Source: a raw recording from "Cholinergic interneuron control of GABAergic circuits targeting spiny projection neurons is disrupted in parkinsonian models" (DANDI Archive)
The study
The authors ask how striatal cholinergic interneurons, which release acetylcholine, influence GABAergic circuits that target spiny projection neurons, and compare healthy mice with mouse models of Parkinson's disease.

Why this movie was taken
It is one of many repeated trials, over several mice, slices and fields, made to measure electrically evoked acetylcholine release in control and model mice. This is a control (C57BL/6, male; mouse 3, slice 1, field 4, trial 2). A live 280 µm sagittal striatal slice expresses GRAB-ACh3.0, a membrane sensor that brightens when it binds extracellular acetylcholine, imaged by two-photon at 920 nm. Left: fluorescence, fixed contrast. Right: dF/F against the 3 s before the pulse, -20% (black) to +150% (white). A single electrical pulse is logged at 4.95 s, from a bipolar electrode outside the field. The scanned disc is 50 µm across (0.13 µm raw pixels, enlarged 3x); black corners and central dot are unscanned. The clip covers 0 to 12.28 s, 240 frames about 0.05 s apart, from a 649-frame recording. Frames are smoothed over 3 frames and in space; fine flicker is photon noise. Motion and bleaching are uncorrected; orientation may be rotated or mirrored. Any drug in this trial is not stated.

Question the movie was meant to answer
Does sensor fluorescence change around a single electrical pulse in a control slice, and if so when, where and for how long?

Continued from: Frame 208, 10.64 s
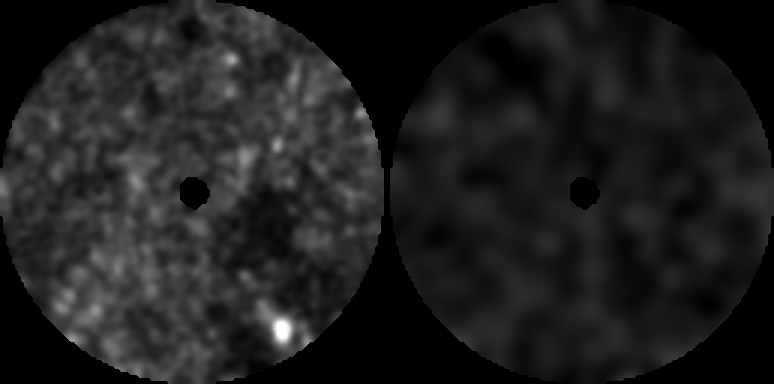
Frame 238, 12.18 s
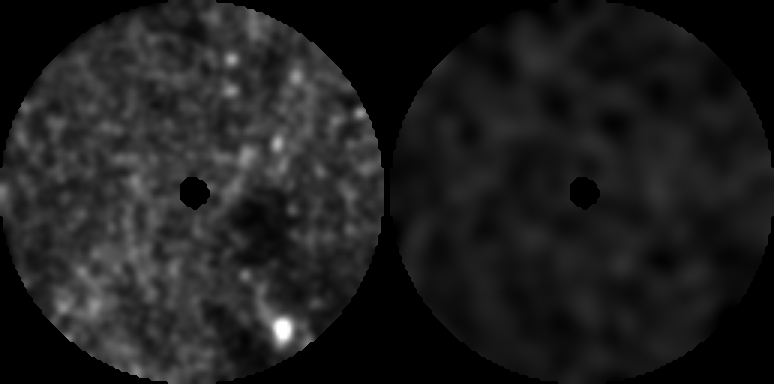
The neuropil stays at rest from about 5.7 to 7.2 s after the logged pulse, and its cholinergic axons show no further joint release. GRAB-ACh3.0 dF/F averages about 4 points below zero, the end of a slow decline that began before the pulse and probably reflects bleaching. Its faint patches, including one at the rim at 11.66 s, are gone by the next sampled moment. The oblique strand sharpens around 11.4-11.9 s and then softens without a matching dF/F rise, again favouring noise or slight focus change.

Across this trial, one pulse was followed by one acetylcholine transient throughout the responsive neuropil. Its rise fits within about one 50 ms scan once frame averaging is allowed for. It then fell with a time constant near 0.23 s, losing over half its height in about 0.2 s and reaching the drifting baseline about 1 s after the pulse. That course suits a brief, shared volley ended by rapid breakdown, with sensor unbinding possibly stretching the tail. The movie cannot show whether the pulse drove these axons directly or through other inputs, nor measure the resting tone.

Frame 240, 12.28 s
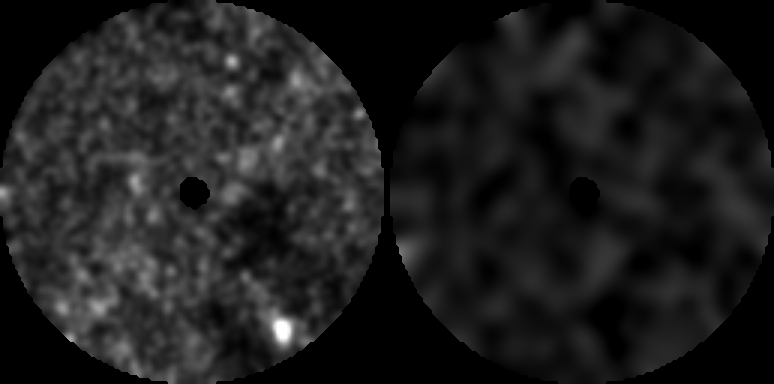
The neuropil is still at rest about 7.3 s after the logged pulse, with no sign that the cholinergic axons released acetylcholine again. GRAB-ACh3.0 dF/F becomes patchier at 12.28 s, but patches slightly above and below zero lie side by side and the field as a whole does not rise. Evoked release looked quite different, lifting the responsive neuropil together. The graininess probably comes from less frame averaging at the end of the clip, so it should not be read as many small release events. A rim patch near 35% appears strongly only in this last frame, so local release there cannot be tested. It lies almost where a lone patch flared at 5.60 s, on an edge that is noisier than the middle, so edge noise is likelier.

The oblique strand blurs while a thin strand on the far side of the centre appears, again without a clear matching dF/F change. The compact bright spot and sensor-poor area keep their places, so the same tissue has been sampled to the end.

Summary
Cholinergic interneurons send dense, branching axons through the striatal neuropil. GRAB-ACh3.0 brightens as acetylcholine from their varicosities binds it and dims as acetylcholinesterase and diffusion remove transmitter and the sensor unbinds. From 0 to 4.83 s the slice stayed at rest, with no resolvable release; mean dF/F slid from about 5% to just below zero, probably by bleaching. Acetylcholine then appeared across the neuropil: displayed dF/F began rising at 4.88 s and peaked near 80% (about 60-95% from place to place) at 4.98-5.04 s. Allowing for frame averaging, the rise fits within one 50 ms scan. The signal then fell everywhere with a time constant near 0.23 s, to 35-45% at 5.19 s and about 20% at 5.34 s, and reached the drifting baseline about 1 s after the pulse. No field-wide second release followed through 12.28 s, when bleaching had probably taken the baseline to about -4%. This course suits one synchronous volley ended by rapid breakdown, with sensor unbinding possibly stretching the tail. A sensor-poor area, probably a cell body, vessel or fibre bundle, rose less, partly because the display damps dim pixels. The resting acetylcholine tone remains unknown.

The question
Yes: sensor fluorescence rose once around the pulse, and this trial shows it clearly. The rise is visible at 4.88-4.93 s, peaks at 4.98-5.04 s, loses over half its height by about 5.2 s, is lost in single patches by about 5.6 s, and in the field average ends at about 6.0-6.1 s, so it lasts about 1 s. It covers nearly all the neuropil, but is weaker in the sensor-poor area and nearly absent at the compact bright spot and weak at some bright puncta, whose light is probably largely insensitive to acetylcholine. The centre-to-rim spread is very probably scan timing: three other control fields show it too. The exact onset stays within one scan. Those fields also show a single transient; two from this mouse decay alike, near 0.22 s, but one from another mouse decays near 0.6 s, so duration varies. This clip cannot show a difference from model mice, and with the drug condition unstated it cannot identify how the axons were recruited.

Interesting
1. Acetylcholine rose everywhere but unevenly, and the uneven pattern was stable: averages at 4.98 and 5.14 s share no raw frames yet match well (correlation about 0.6, near zero at rest). Membranes may carry different shares of responsive sensor, or release may be denser in places. Confident that the pattern is real, unsure of its cause. Saturating the sensor with a muscarinic agonist, then labelling cholinergic axons, would separate these.

2. No dip or rebound followed the volley (6.01-12.28 s) beyond the steady bleaching trend. In slices, thalamic drive can make cholinergic interneurons pause for about 0.6-1 s (PMC12187130), but the 1 s sensor tail would hide much of such a pause, and tone may be too low to show one. Low confidence. Recording interneuron firing during imaging, and blocking the sensor with a muscarinic antagonist to measure tone, would help.

3. A patch beside the oblique strand matched its surroundings at the peak, then stayed 10-20 points above them from 5.19 to 5.40 s, decaying at about 0.33 s. Slower local clearance fits better than a more responsive process; a small late release is possible. Moderate to low confidence. Check whether it recurs across trials, then partly inhibit acetylcholinesterase, which prolongs such signals (PMC13449880), and compare local decays.

